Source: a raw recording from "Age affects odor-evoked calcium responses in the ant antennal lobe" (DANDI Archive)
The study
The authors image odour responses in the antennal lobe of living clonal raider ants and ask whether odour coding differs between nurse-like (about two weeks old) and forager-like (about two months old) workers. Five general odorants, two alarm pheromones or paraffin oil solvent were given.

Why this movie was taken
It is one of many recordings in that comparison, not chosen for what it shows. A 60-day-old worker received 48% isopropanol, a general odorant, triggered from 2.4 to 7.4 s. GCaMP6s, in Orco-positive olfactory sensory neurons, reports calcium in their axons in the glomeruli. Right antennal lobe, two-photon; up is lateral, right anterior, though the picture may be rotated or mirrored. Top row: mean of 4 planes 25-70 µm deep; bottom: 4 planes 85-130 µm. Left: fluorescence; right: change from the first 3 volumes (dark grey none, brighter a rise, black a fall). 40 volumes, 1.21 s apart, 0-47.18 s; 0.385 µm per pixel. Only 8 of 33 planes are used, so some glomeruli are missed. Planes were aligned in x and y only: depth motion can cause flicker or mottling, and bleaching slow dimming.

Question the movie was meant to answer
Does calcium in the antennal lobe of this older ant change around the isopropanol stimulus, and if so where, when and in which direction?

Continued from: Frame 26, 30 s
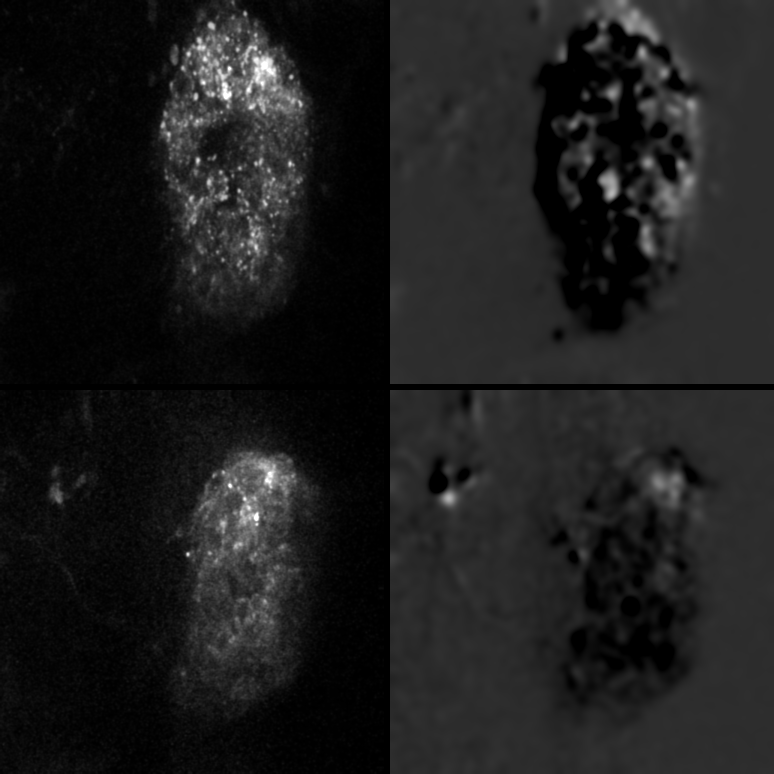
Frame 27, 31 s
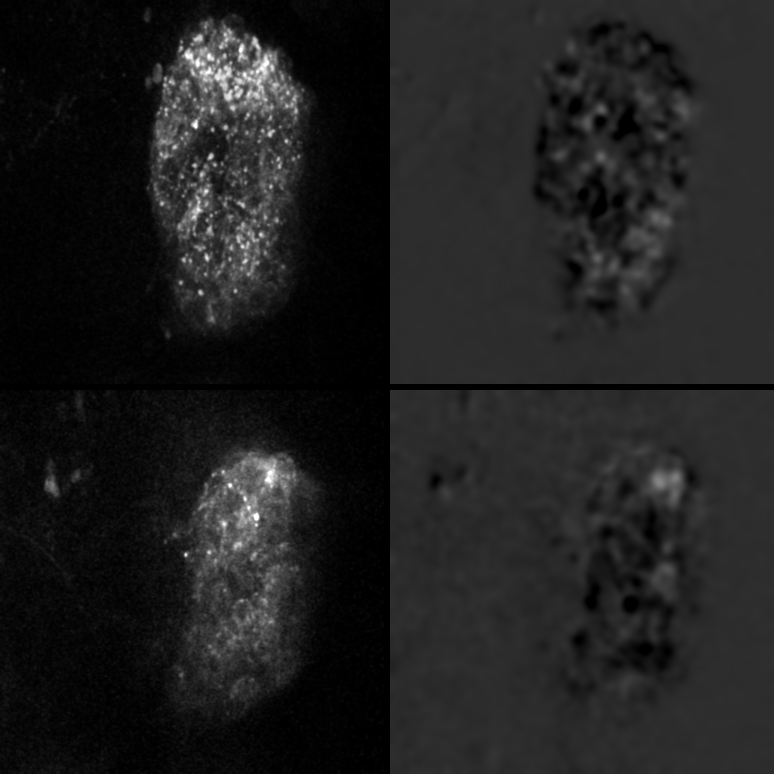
The brain has come back near its resting position, and both isopropanol-recruited groups of axon terminals can be read again, still holding calcium about 24 s after the trigger ended. The lateral-anterior glomerulus returns as a compact rise standing well above its surroundings. A fainter patch stands out again farther medially along the deep lobe's anterior margin, where the second unit lay, so its disappearance at 29 s was displacement rather than recovery. Its weakness could mean calcium is finally being cleared, but falls across the remaining deep neuropil show that alignment is still imperfect.

The shallow lobe's puncta and outline have shifted back posteriorly, and its opposed edge falls and rises collapsed within one volume. The bright central patch vanished with them, supporting motion as its cause. A weak, diffuse rise remains in the medial-anterior shallow lobe, but a similar one appeared at 1 s, before odour, so it is probably residual displacement.

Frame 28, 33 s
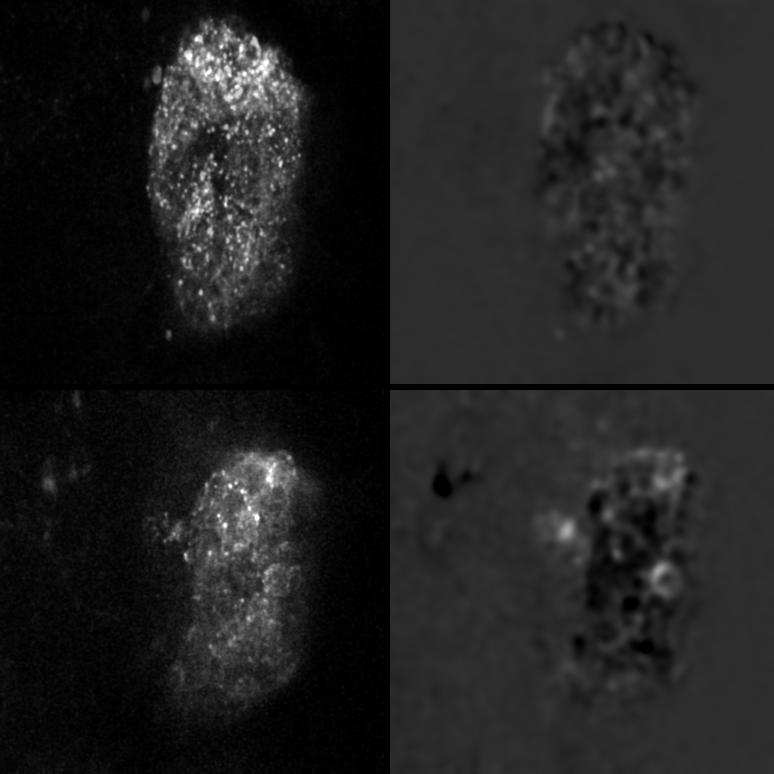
The medial anterior axon terminals still show raised calcium about 25 s after the isopropanol trigger ended, and the deep planes now cut their glomerulus so that it stands out as a ring around a dimmer core. The fluorescence shows the same ring, strengthening the idea that these sensory axons end mainly in the rim. Its signal more than doubled within one volume, long after odour, so this is a change of depth rather than new calcium, and the faintness at 31 s was probably poor alignment rather than clearance.

The lateral-anterior rise has become patchier, with less of a bright centre, but its average level over the glomerulus has hardly changed, still about a third above rest. The altered texture also fits a depth shift, so no sudden recovery need be invoked. The labelled body far posterior to the deep lobe dims sharply, while a labelled cluster beside the lobe's posterior edge appears, near the spot seen at 22 s, so this is more likely tissue entering the planes than newly excited axons.

The shallow lobe has settled close to baseline, and its medial-anterior rise has weakened into the mottling, as expected of displacement.

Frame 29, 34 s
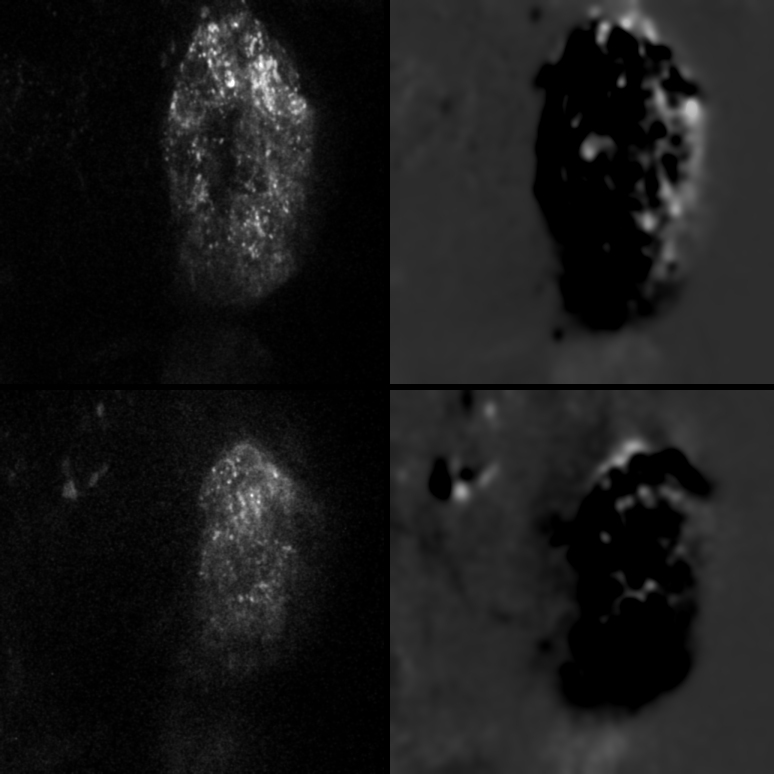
The ant's brain has lurched again, this time displacing shallow and deep neuropil together, so the sensory axons' calcium cannot be read about 26 s after the isopropanol trigger ended. Within one volume, fluorescence falls across most of both depths. The shallow lobe has shifted anteriorly, its medial end is drawn laterally and its dark central pocket has widened, while rises line its anterior margin and lateral tip. The deep lobe narrows and loses its medial end, and the labelled bodies outside it move too. Inhibiting axon terminals could not do this, so a strong muscle contraction that tilts or lifts the brain is more likely.

A patch stands out near the shallow centre, about 17 µm from the one at 30 s but where a weaker one lay at 27 s, when the shallow lobe had nearly this same posture. That ties it to posture rather than to odour. A faint glow medial to the lobe at both depths is probably other labelled tissue carried into view. The ring-shaped glomerulus and the lateral-anterior one are both unidentifiable, and their disappearance is not evidence of recovery.

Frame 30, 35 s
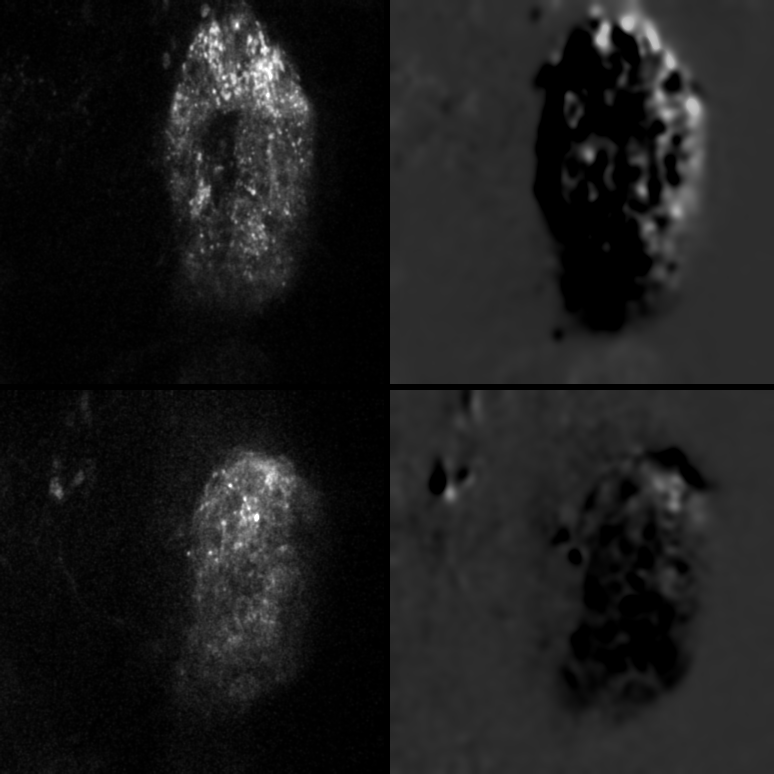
The deep planes show the lobe returning while the shallow planes still show it displaced, and calcium that probably remains in the isopropanol-recruited lateral-anterior axon terminals shows through again, about 28 s after the trigger ended. Their rise lies just inside the corner, beside a fall at the corner itself, so the glomerulus is still displaced and its level cannot be read as decay. A fainter patch farther medially along the anterior margin may be the second unit, but it lacks the ring seen at 33 s.

The deep neuropil has widened, regained its medial end and lost much of its broad fall within one volume, which supports movement over inhibition of sensory axons. The shallow lobe stays anteriorly displaced, with falls posteriorly and medially and rises along its anterior margin. This deep-recovered, shallow-displaced pattern also appeared at 27 and 30 s. If the volume is scanned from the surface downward, it would mean that the brain relaxed partway through the volume, not that the shallow tissue recovers more slowly. The shallow central patch stays in place but weakens and breaks into smaller spots although the outline barely changed, so it depends on exact depth as well as posture.

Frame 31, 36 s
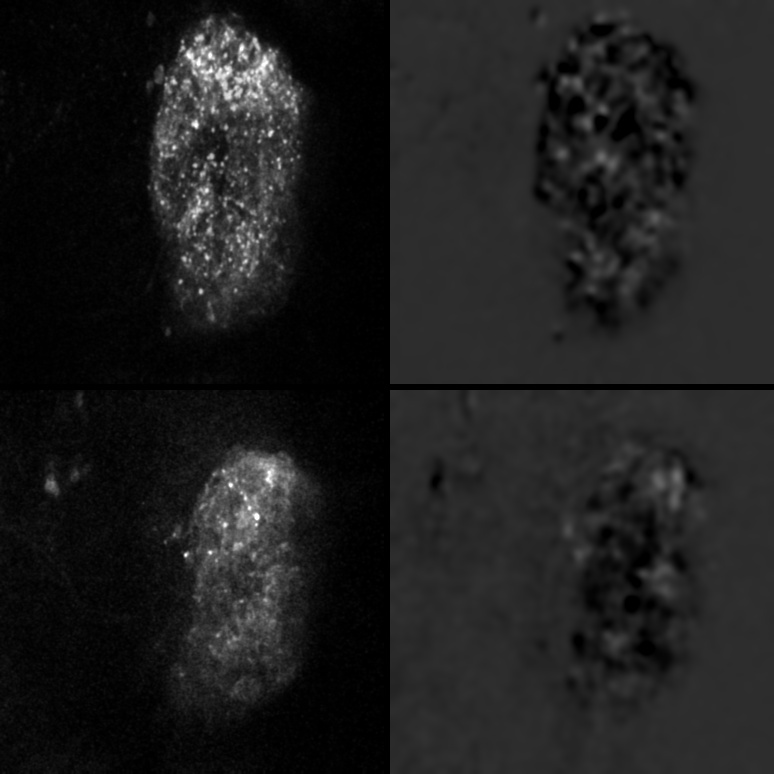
The brain has swung back near its resting position, and both isopropanol-recruited groups of axon terminals appear to hold raised calcium about 29 s after the trigger ended. The lateral-anterior glomerulus shows a modest, compact rise, and a weaker rounded patch marks the medial anterior unit, supporting its tentative identification at 35 s. The lateral-anterior response is clearly below its early plateau, which fits slow recovery, but scattered falls in the deep neuropil show that depth still differs from baseline.

The shallow lobe regained its medial end and dense puncta within one volume, while its broad fall and anterior rise collapsed into mottling. The glow medial to it also vanished, as expected of tissue carried briefly into view. Weak rises in its medial half are no stronger than those seen before odour.

Near the deep lobe's medial end, axons outline a small ring without a matching strong rise. It is probably an unrecruited glomerulus, suggesting that rim-weighted terminals reflect anatomy rather than odour.

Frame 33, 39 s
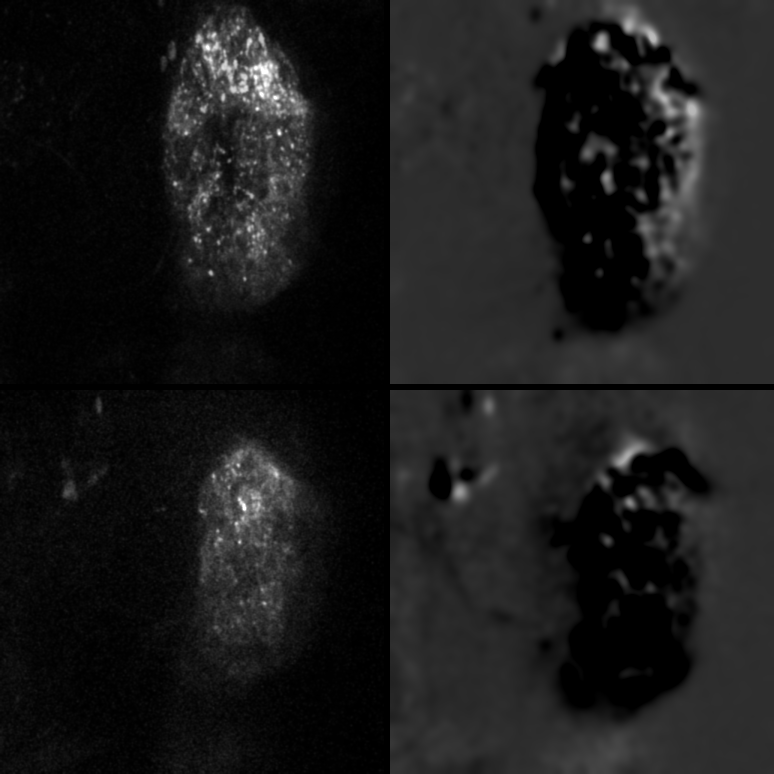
Another abrupt brain movement has interrupted the readout, just after one of the calmest views of the late response. At 38 s, about 30 s after the isopropanol trigger ended, the shallow lobe was close to baseline, while the deep lateral-anterior and medial anterior terminals still formed separate rises of similar size, each a little over 20% above rest. Neither had fallen since 36 s, the medial one even gaining as alignment improved, so calcium recovery is slow and incomplete.

Within the next volume, fluorescence falls across most of both depths. The shallow lobe shifts anteriorly and its medial end retracts laterally; the deep lobe narrows to a pointed lateral tip, and the labelled bodies outside it move too. Widespread inhibition of sensory axons would not displace tissue. The anterior shallow rise and the glow medial to the lobe recur much as at 34 s, suggesting that a repeated muscle contraction drives the brain into a similar posture. The rise at the deep lateral tip follows the displaced outline, so it is probably not a newly recruited glomerulus. Neither responsive unit can be identified now.

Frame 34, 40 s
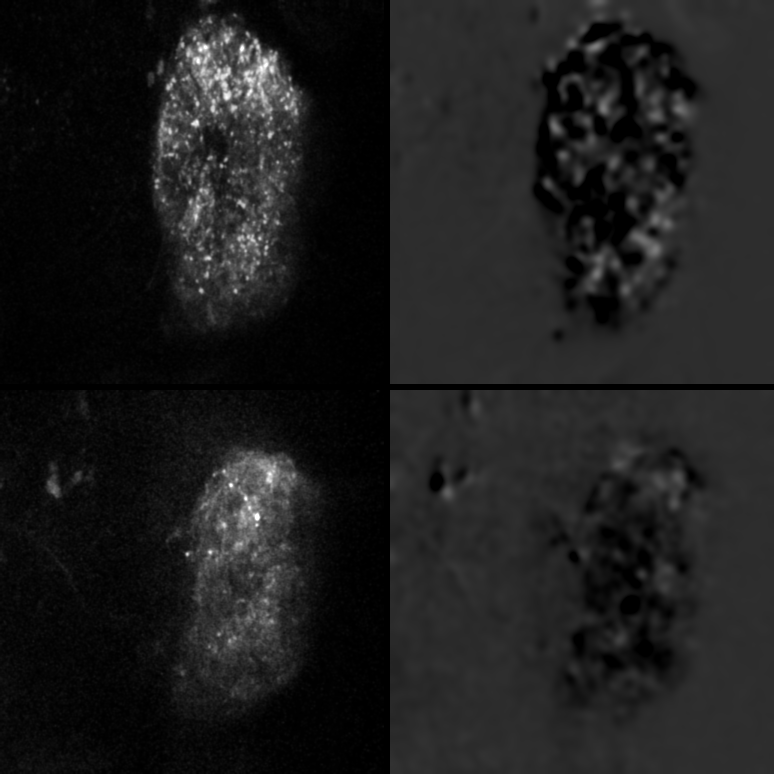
The brain is relaxing back from its latest movement, and the isopropanol-recruited lateral-anterior axon terminals probably show through again, about 33 s after the trigger ended. A modest rise reappears just inside that corner of the deep lobe, with small falls beside it, so some calcium likely remains but its level cannot be compared with 38 s. A faint patch farther medially along the anterior margin could be the second unit, but it is too weak to identify.

The deep lobe has widened and lost most of its broad fall within one volume, while the rise at its lateral tip has faded, supporting displacement rather than inhibition or a newly recruited glomerulus. The shallow lobe has regained its medial end, and the glow beyond it has gone. Its puncta remain misaligned, however: falls persist along the posterior margin, and strong rises and falls intermingle elsewhere. The shallow planes again lag the deep ones, as at 35 s; if they were scanned first, they simply caught the end of the movement. No odour response can be separated there.

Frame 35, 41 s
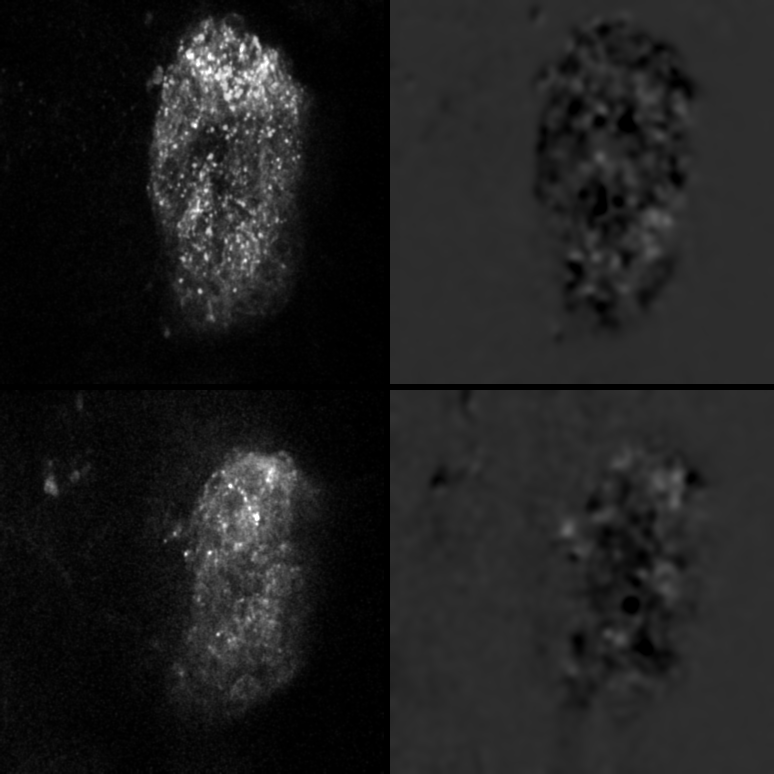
The brain has settled again, and both isopropanol-recruited groups of axon terminals are readable, still holding some calcium about 34 s after the trigger ended. The lateral-anterior rise remains modest, with a small fall at the corner itself, while the medial anterior unit has returned as a rounded patch of nearly similar strength. The faint patch at 40 s was therefore probably this unit, blurred by displacement. The lateral-anterior terminals have lost most of their early lead, consistent with the different recovery rates noted at 22 s.

In the shallow lobe, the strong intermingled rises and falls shrank to weak mottling within one volume, confirming that they were motion. The remaining medial-anterior rise resembles earlier ones, including before odour, so it is not a separable response. A labelled cluster reappears just posterior to the deep lobe, probably carried into the planes as at 33 s. Near the medial end, the small ring of axons seen at 36 s is visible again without a matching strong rise, which supports its being an unrecruited glomerulus.

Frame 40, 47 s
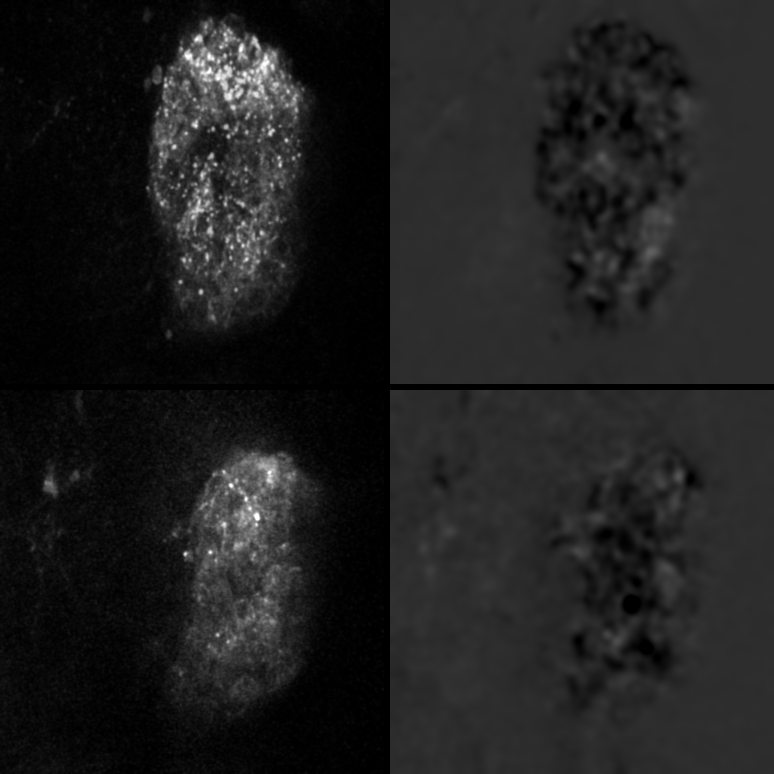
The isopropanol-recruited axon terminals have recovered most of their calcium rise, but perhaps not all of it, as the recording ends about 40 s after the trigger ended. With the brain free of large movements since 41 s, the deep lateral-anterior glomerulus has shrunk to a faint, uneven rise beside the corner's persistent fall, only a few percent above rest. The medial anterior unit kept a rounded patch, about 20% above rest, through 46 s and is now weaker; that last step is within one volume, so slight depth movement may contribute. The labelled cluster posterior to the deep lobe also faded, fitting tissue leaving the planes.

In the shallow medial-anterior lobe, a glomerulus-sized rise recurred in most volumes since 41 s. Late calcium is possible, but the same area swung further before odour, from a rise at 1 s to a fall at 2 s, so motion remains likelier.

Overall, this older ant shows a sparse, slow calcium increase in two deep glomeruli, probably a faint third one beside the medial unit, a probable shallow posterior-lateral response that was about as strong as the medial unit but briefer, and no convincing inhibition.

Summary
Olfactory sensory axons carry odour signals from the antenna into the antennal lobe's glomeruli, where GCaMP6s reports calcium in their terminals. Before odour (0-2 s), only motion-like mottling appeared. Isopropanol, triggered from 2.4 to 7.4 s, recruited few terminals. A deep lateral-anterior glomerulus began to rise at 5 s, brightened strongly by 6 s and at least doubled its fluorescence by 8 s. A medial anterior unit emerged at 6 s and peaked about 60% above rest at 8-10 s, with a fainter third patch just medial to it. A shallow posterior-lateral patch probably responded too, also reaching about 60% at 8 s but fading into the mottling by about 22 s. The shallow lobe as a whole rose a few percent, from scattered light, weak drive or motion.

Calcium long outlasted the trigger: the lateral-anterior terminals declined gradually from about 11 s, to 75% above rest at 16 s and 50% at 22 s, while the medial unit stayed near 40-45% from 16 to 24 s. From 25 to 40 s, repeated brain movements interrupted the readout, producing broad apparent falls that reversed as the lobe returned. In calmer volumes (28, 31, 38, 41 s) both deep units were still raised. By 47 s only faint rises remained. Prolonged firing or slow calcium clearance could explain this persistence; in carpenter ants, projection neurons too can return to baseline over several seconds (PMC2841603).

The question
Yes: calcium rises around the stimulus, and the movie answers this partly. Direction and place are clear for two deep glomeruli, lateral-anterior and medial anterior, flat at 0 s, bright by 6-8 s, still raised at 16 s and nearly recovered at 47 s. The shallow posterior-lateral rise is probable but contaminated by motion. All three recur in a second isopropanol recording from this ant. No convincing decrease occurred: the large falls at 25, 29, 34 and 39 s came with displaced tissue and reversed.

Recovery timing is approximate, and unsampled planes may hide other responses. Without a solvent trial, isopropanol is not proven to be the cause: propionic acid raised similar deep units in this ant, so they may be broadly tuned or respond to odour delivery itself. Two other older ants given isopropanol looked different, one with a widespread deep rise and one without these units, so sparseness may not generalise. An effect of age cannot be judged.

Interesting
First, the two deep glomeruli recovered differently: the stronger lost its lead by 38-41 s. In the second isopropanol recording the medial unit again outlasted the lateral one. Their receptors may differ in sensitivity or shut-off, or their terminals in calcium clearance. Confidence is moderate, since depth drift contributes. Trials at several concentrations, with odour measured at the antenna and a calcium-insensitive marker, would test this.

Second, the medial unit often looked like a ring (16, 33 s), and an apparently unrecruited glomerulus showed one throughout calm volumes. Sensory terminals may concentrate in the rim, leaving the core to other neurons. Confidence is moderate; high-resolution stacks with presynaptic and projection-neuron labels would show it.

Third, large movements began at 25, 29, 34 and 39 s, roughly every 4-5 s, into similar postures, then stopped. Each reached the shallow planes last, as a movement of a second or two would if volumes are scanned from the surface. This could be rhythmic muscle activity, such as feeding or pumping. The same ant's other recordings lack such a bout, so a link to odour is doubtful. Filming the head and mouthparts during odour, solvent and no-stimulus trials would test this.

